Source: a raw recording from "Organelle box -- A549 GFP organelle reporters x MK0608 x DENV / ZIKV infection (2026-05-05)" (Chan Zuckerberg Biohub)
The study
Live human A549 lung adenocarcinoma cells, each well carrying one GFP organelle marker and one mCherry virus reporter, are filmed with or without dengue or Zika virus, and with the antiviral MK-0608 (blocks viral genome replication) or its solvent DMSO.

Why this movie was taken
It is one of 16 fields of well E2, uninfected with DMSO, the vehicle control for Zika-infected and drug-treated wells with the same markers. Fields may overlap and are not independent replicates. Top left: GFP-SEC61B (endoplasmic reticulum), a maximum projection that may not span the whole cell depth. Top right: label-free phase, one plane. Bottom left: mCherry pAL17, a Zika translocation sensor; from general knowledge, such sensors are anchored in the endoplasmic reticulum and enter the nucleus once cut by the viral protease. Bottom right: merge, GFP green, mCherry magenta. Spinning-disk confocal, 0.353 µm per pixel, gamma 0.7, bright parts may saturate; no bleaching, drift or focus correction. Only four frames, 0, 6, 12 and 18 h after the first; cells can move, divide or detach unseen between them.

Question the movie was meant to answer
Without virus or drug, how do the cells, the endoplasmic reticulum marker and the sensor's location look over 18 h, and does anything change?

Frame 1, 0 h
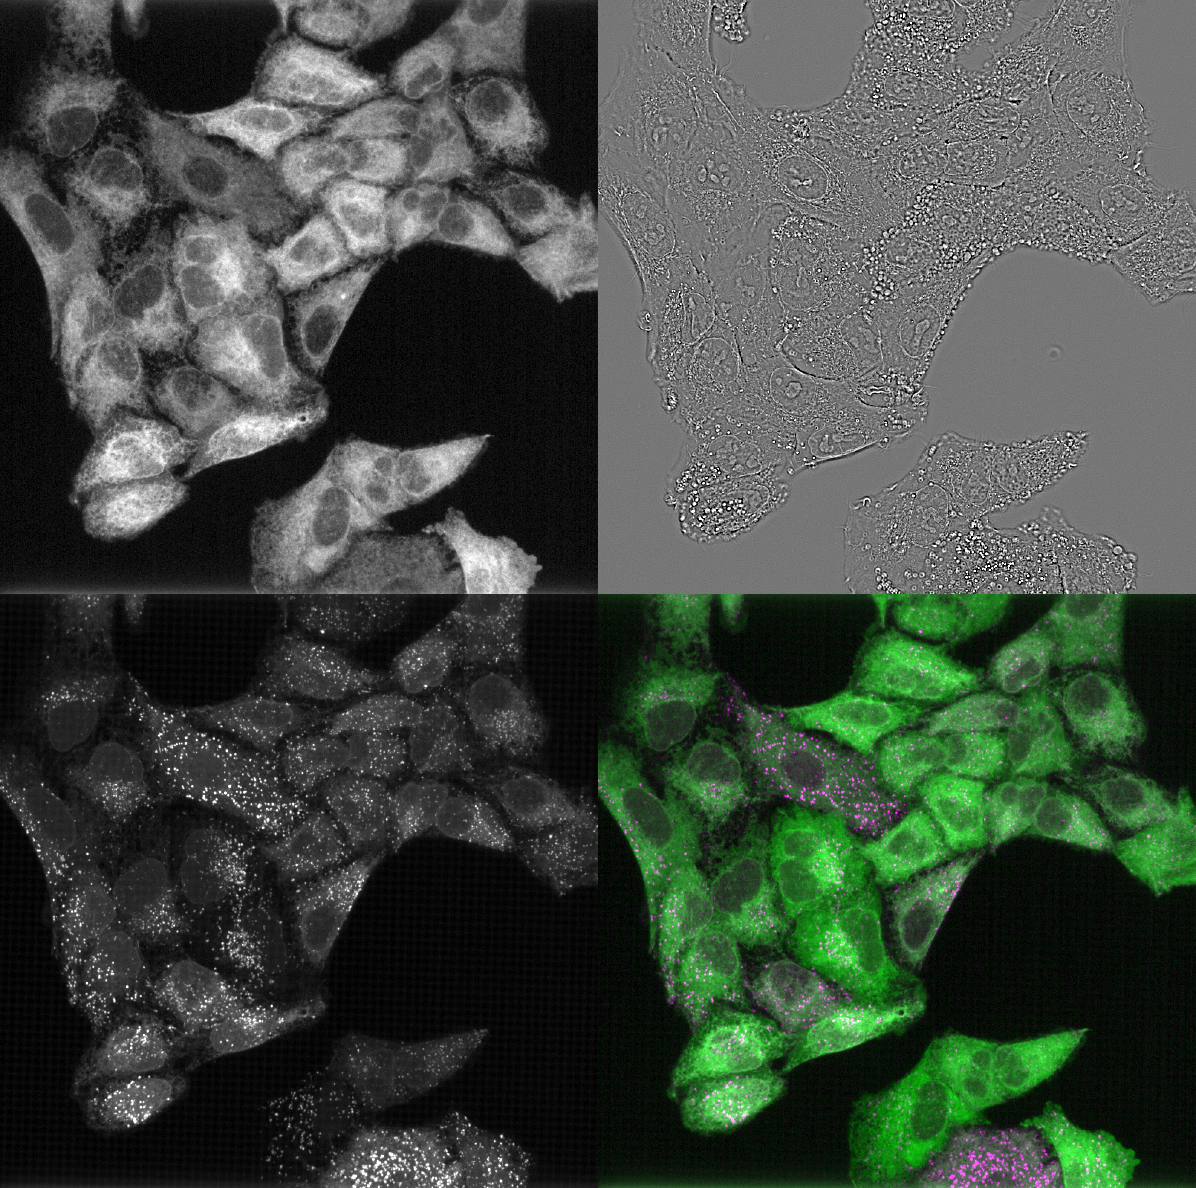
These are A549 lung carcinoma cells, growing as cohesive epithelial islands with bare substrate to spread into. SEC61B is a tail-anchored subunit of the ER protein-import channel, so its GFP fusion marks ER membrane, including the nuclear envelope. Here it forms a dense cytoplasmic meshwork, a thinner lacy periphery and rims around dark nuclei. Several cells contain lobed or multiple nuclei, plausible in this aneuploid cancer line.

The pAL17 sensor should stay tethered to the ER until Zika NS2B-NS3 protease cuts it, freeing mCherry to enter the nucleus, as in a similar published reporter (PMC9640912). With no virus present, these wells show the uncut state and any background nuclear signal. Sensor signal is a faint cytoplasmic haze with some nuclear rims, plus many bright puncta, often clustered beside the nucleus. No nucleus is strongly filled, but many carry a dim haze, and in flat cells it is stronger than in the thin cytoplasm around it. The baseline is therefore not an empty nucleus; slight release, overlying ER or autofluorescence could each contribute. The puncta are probably lysosomes, where mCherry stays fluorescent (PMC3931630), but aggregates or autofluorescent granules could look similar.

Expression varies: one elongated cell has weak SEC61B but abundant puncta. Phase shows flat, attached cells with nucleoli and many refractile granules, possibly lipid droplets or lamellar bodies. The population looks viable, with no widespread rounding or detachment.

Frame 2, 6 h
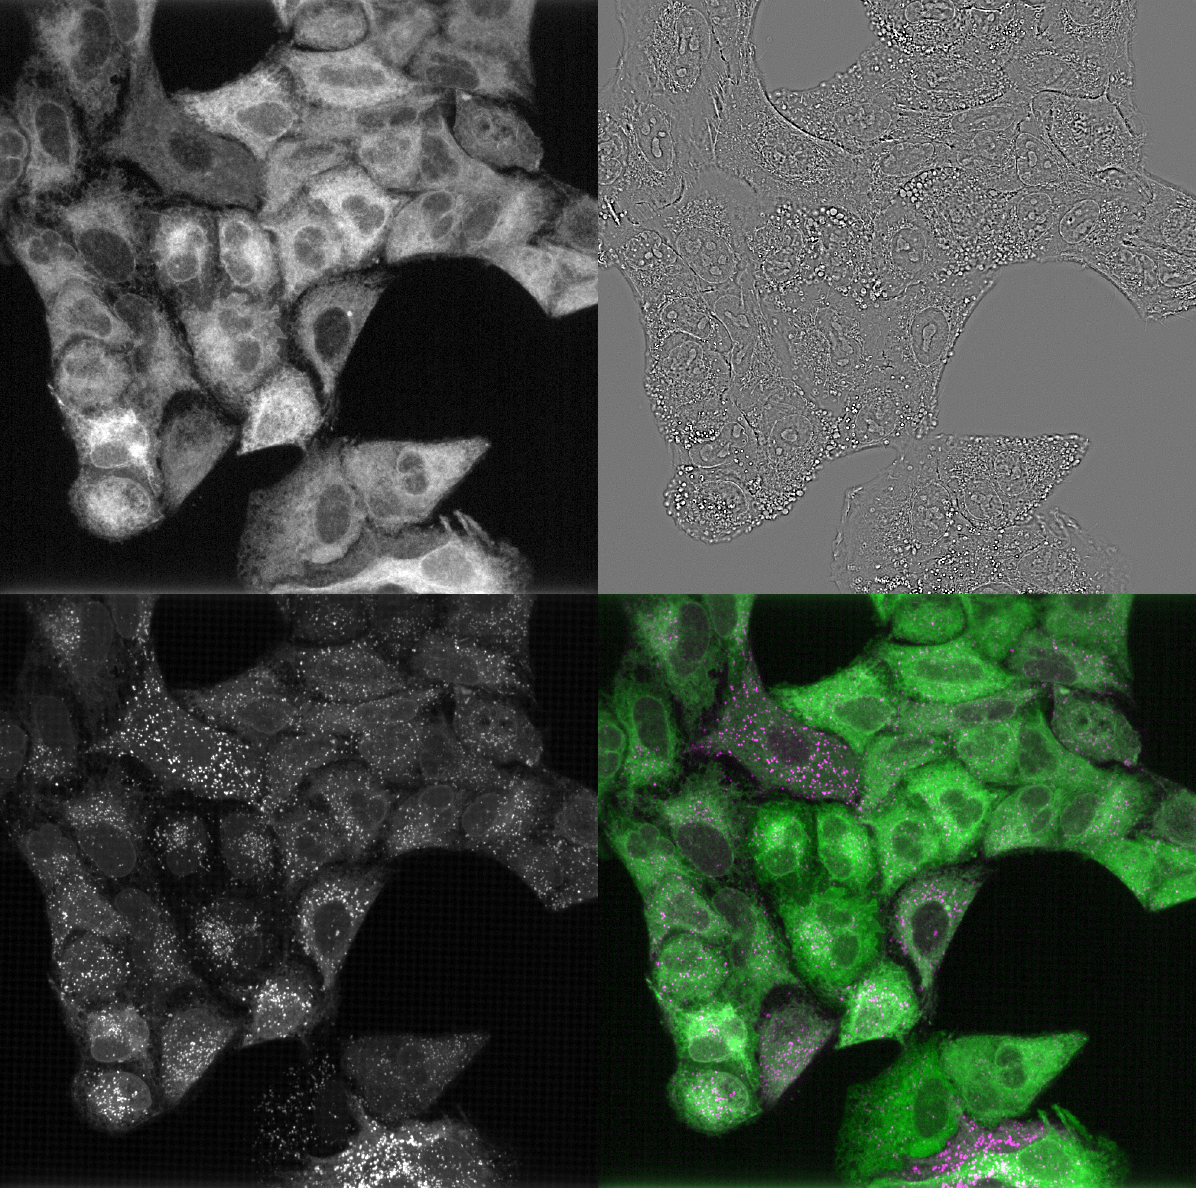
A cell near the outer right margin is dividing. It was in interphase at 0 h, with a clear SEC61B nuclear rim; now the rim is gone, ER threads through its centre around small dark patches, and phase shows clumped, thread-like chromosomes instead of nucleoli. The nuclear envelope has probably broken down, although the mitotic stage is unclear, so the even sensor signal across this cell's centre is not nuclear entry in an interphase cell.

The epithelial islands keep rearranging, with cells shifting past one another and spreading at free margins; bare area falls from about 32% to 28% of the field. The main island's lower end now meets the small island through a thin lamella, and a SEC61B-bright cell at that island's base has flattened and put out spiky edge projections. The SEC61B-poor, puncta-rich cell has reshaped but kept its expression pattern, so this variation probably reflects stable differences in transgene expression.

Where a large cell with a lobed or double nucleus lay, two smaller cells now sit side by side, both with little diffuse sensor and clustered puncta, one with a bilobed nucleus. They are probably its daughters, although unseen movement could also explain the pair.

Without protease, no interphase nucleus fills strongly. The cell at the bare margin has a nucleus clearly darker than its cytoplasm, while in some flat cells the dim nuclear haze equals or slightly exceeds the surrounding cytoplasm. The ER shows no consistent change, and phase shows no widespread detachment.

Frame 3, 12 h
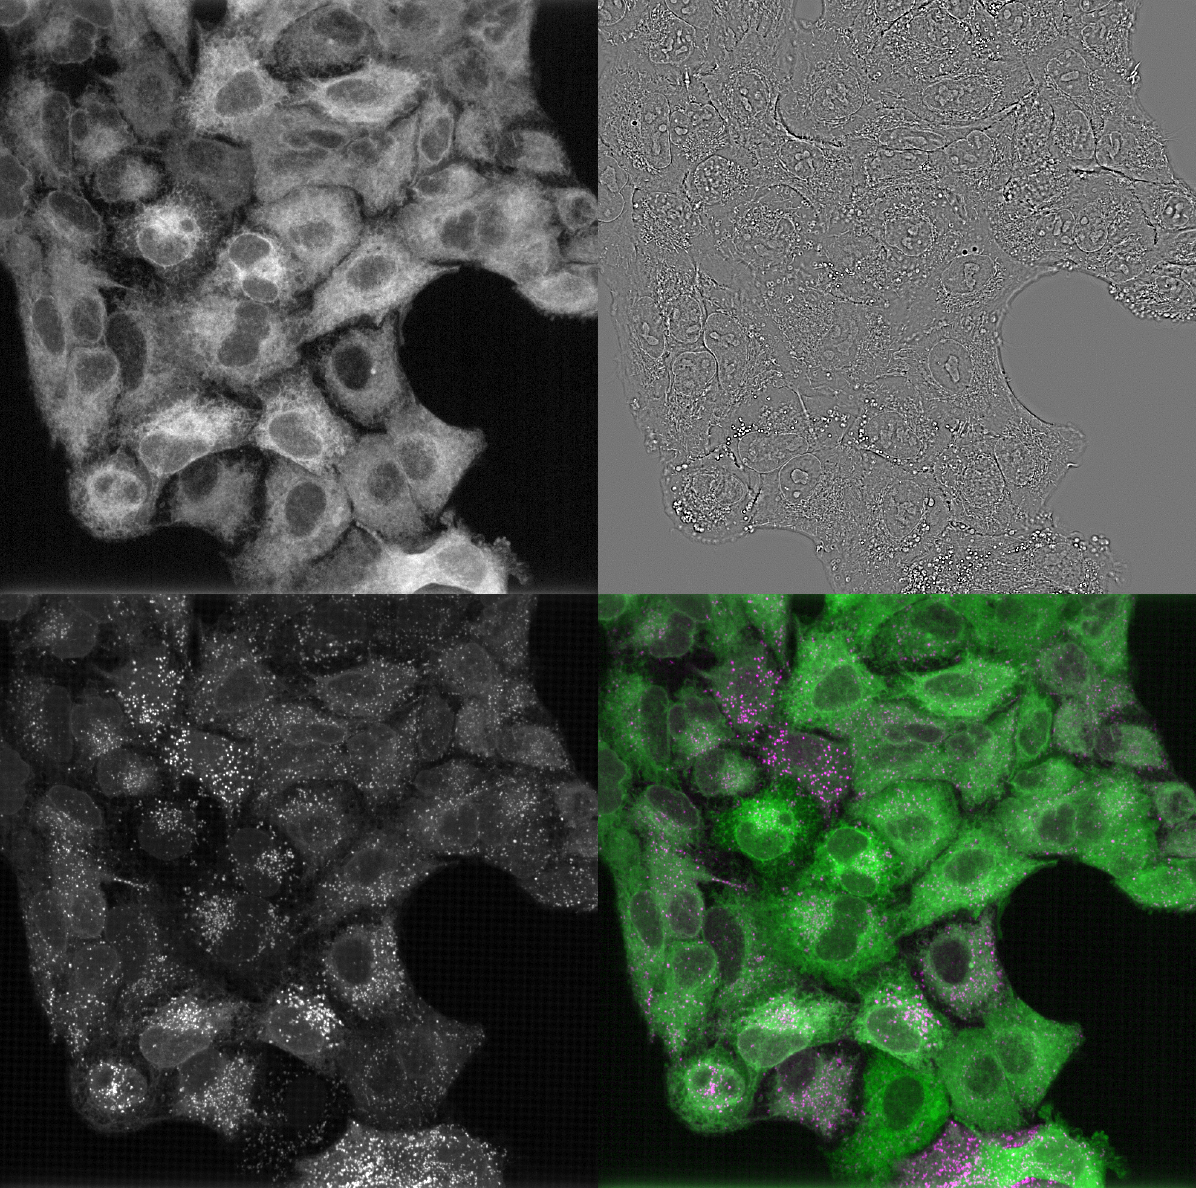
The islands have merged into a nearly continuous sheet: cells have all but closed the upper gap, leaving a small bare pocket at the field edge, and the small lower island now abuts the main one along a broad front. Bare area has fallen from about 28% to 19% of the field. Spreading, migration and division drive this.

The cell seen in mitosis at 6 h has been replaced by two neighbouring interphase cells, probably its daughters and the best-supported division so far. Where the SEC61B-poor, puncta-rich cell lay, two neighbours now share that pattern. They are also probably daughters, which would support heritable differences in transgene expression. The lower island's pointed cell and its neighbour are side by side with rounder nuclei, but both nuclei were already present at 6 h, so this pair is no evidence of a new division. Of the earlier likely daughter pair, the cell with a bilobed nucleus now shows two separate nuclear profiles, and the other has one large profile and one small one, so these cells may keep an irregular nuclear shape through division.

The sensor remains largely punctate, clustering beside several nuclei. Many nuclei carry dim haze, but none fills strongly and the bare-margin cell's nucleus stays dark, giving no sign of protease-like release. SEC61B still marks meshwork and nuclear rims. Refractile granules are about a third less dense than at 6 h, perhaps from flattening, though focus drift could explain it.

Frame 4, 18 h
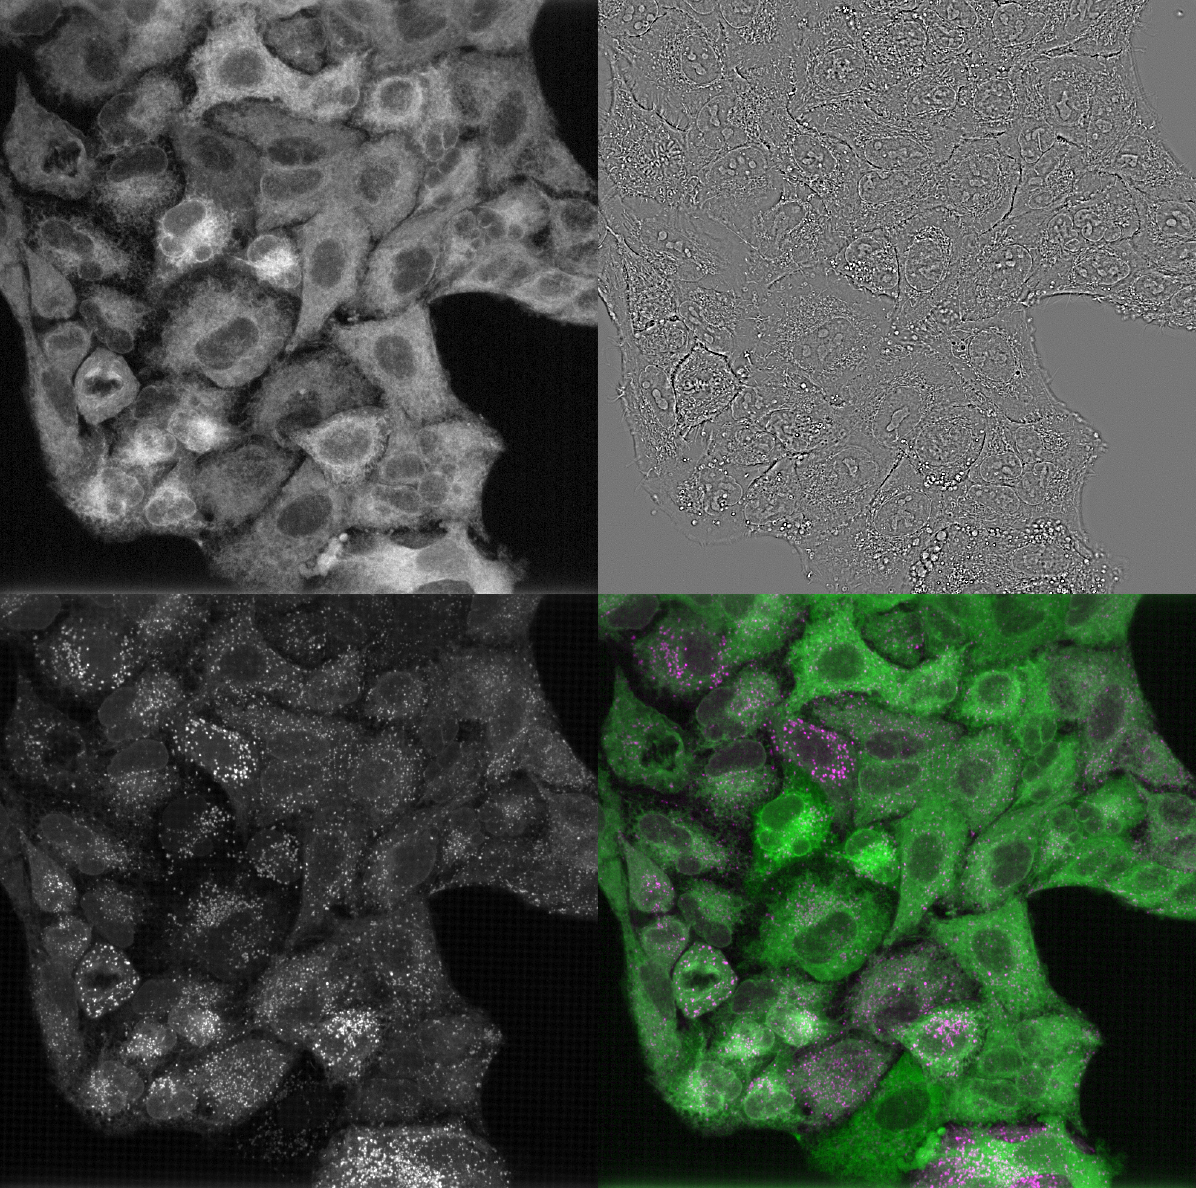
Division is caught again, now in two cells. Near the left margin, a rounded cell has SEC61B-marked ER surrounding a dark central bar with no nuclear rim, fitting a metaphase plate after nuclear envelope breakdown. Another cell farther up has an irregular ER-free centre where phase shows radiating chromosome-like threads, probably prometaphase. At the lower left, four small cells with bright ER and puncta beside their nuclei lie where two larger ER-bright cells were at 12 h, and are probably recent daughters. By eye the field now holds roughly 50 cells, against about 35 at 0 h, although some may have crawled in.

Several cells contain clusters of small, ER-rimmed nuclear profiles, notably at the right margin. The lower island's pair, each with one rounded nucleus at 12 h, now gives way to at least four smaller profiles. Division could explain that group; chromosome missegregation in this aneuploid line, lobed nuclei or phototoxicity are alternatives for the clusters.

Cells keep trading neighbours: the two SEC61B-poor, puncta-rich cells have separated, and the dark-nucleus margin cell has probably moved inward while a neighbour spread into the gap.

The sensor stays punctate and outside the metaphase plate. Interphase nuclei carry about the same dim haze as at 0 h, and none fills strongly. Over 18 h, this field shows proliferation and rearrangement without evident protease-like sensor release or consistent ER remodelling.

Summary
These uninfected A549 cells maintain an epithelial sheet by adhering, crawling and dividing, while SEC61B marks their ER and nuclear envelopes. At 0 h they form islands with bare gaps. By 6 h cells have shifted positions, the small island touches the main one through a thin lamella, and a cell near the right margin is in mitosis, its nuclear rim gone. By 12 h two cells have replaced it, the upper gap is nearly closed and the islands abut broadly. At 18 h one cell has a metaphase-like ER-free bar and another is probably in prometaphase. Bare area falls from about 32% to 16% of the field, while cell number rises from about 35 to roughly 50 by eye.

The pAL17 sensor should remain ER-anchored without viral protease. Its faint cytoplasmic haze and rims fit that; a dim haze over many nuclei is part of the baseline. Its bright puncta, often beside nuclei, are probably lysosomes, where mCherry stays fluorescent (PMC3931630), though aggregates or autofluorescence remain possible. Expression differs between cells throughout, and no widespread rounding or detachment appears.

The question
Largely answered for this field. All four frames show attached, viable-looking cells, a reticular ER with nuclear rims, and a sensor that never fills an interphase nucleus. The population rearranges and becomes more crowded, with mitosis seen at 6 and 18 h. Nuclear haze is the same at 0 and 18 h, and projection cannot separate nuclear mCherry from overlying ER. In two Zika-infected fields from another well with the same markers, nuclei look alike at 0 h, but many fill strongly by 12–18 h, reaching about four times this field's level in the brightest nuclei of one, and SEC61B gathers into dense bodies beside nuclei. Neither change occurs here. Mean SEC61B signal in cells drifts down by about 10%, as in another uninfected field, which spreading or bleaching could explain. Six-hour gaps and non-independent fields prevent measuring division rates or brief changes.

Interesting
1. Several cells show multiple or clustered ER-rimmed nuclear profiles throughout, and a second uninfected field shows them too. Missegregation, failed cytokinesis or lobed nuclei could explain them. The profiles are clear; their cause and any increase are uncertain. Frequent imaging with a chromatin marker, plus unilluminated controls, would test this and phototoxicity.

2. SEC61B-poor, puncta-rich cells persist, and one is probably replaced by two similar cells at 12 h. This could reflect heritable transgene expression, or inherited puncta. I am moderately confident of the pattern, less of the lineage. Tracking, clonal sorting and lysosome staining, with a sensor-free control for autofluorescence, would help.

3. Refractile granules are about 30–40% less dense at 12–18 h than at 0 h, while cells at the bottom edge keep many. Three other fields of the well also end lower, by about 20–35%, though not always steadily. Lipid use, lamellar-body secretion or cell flattening could contribute. Confidence is low because focus may vary and the fields are not independent. Phase stacks with neutral-lipid and lamellar-body markers would distinguish these.

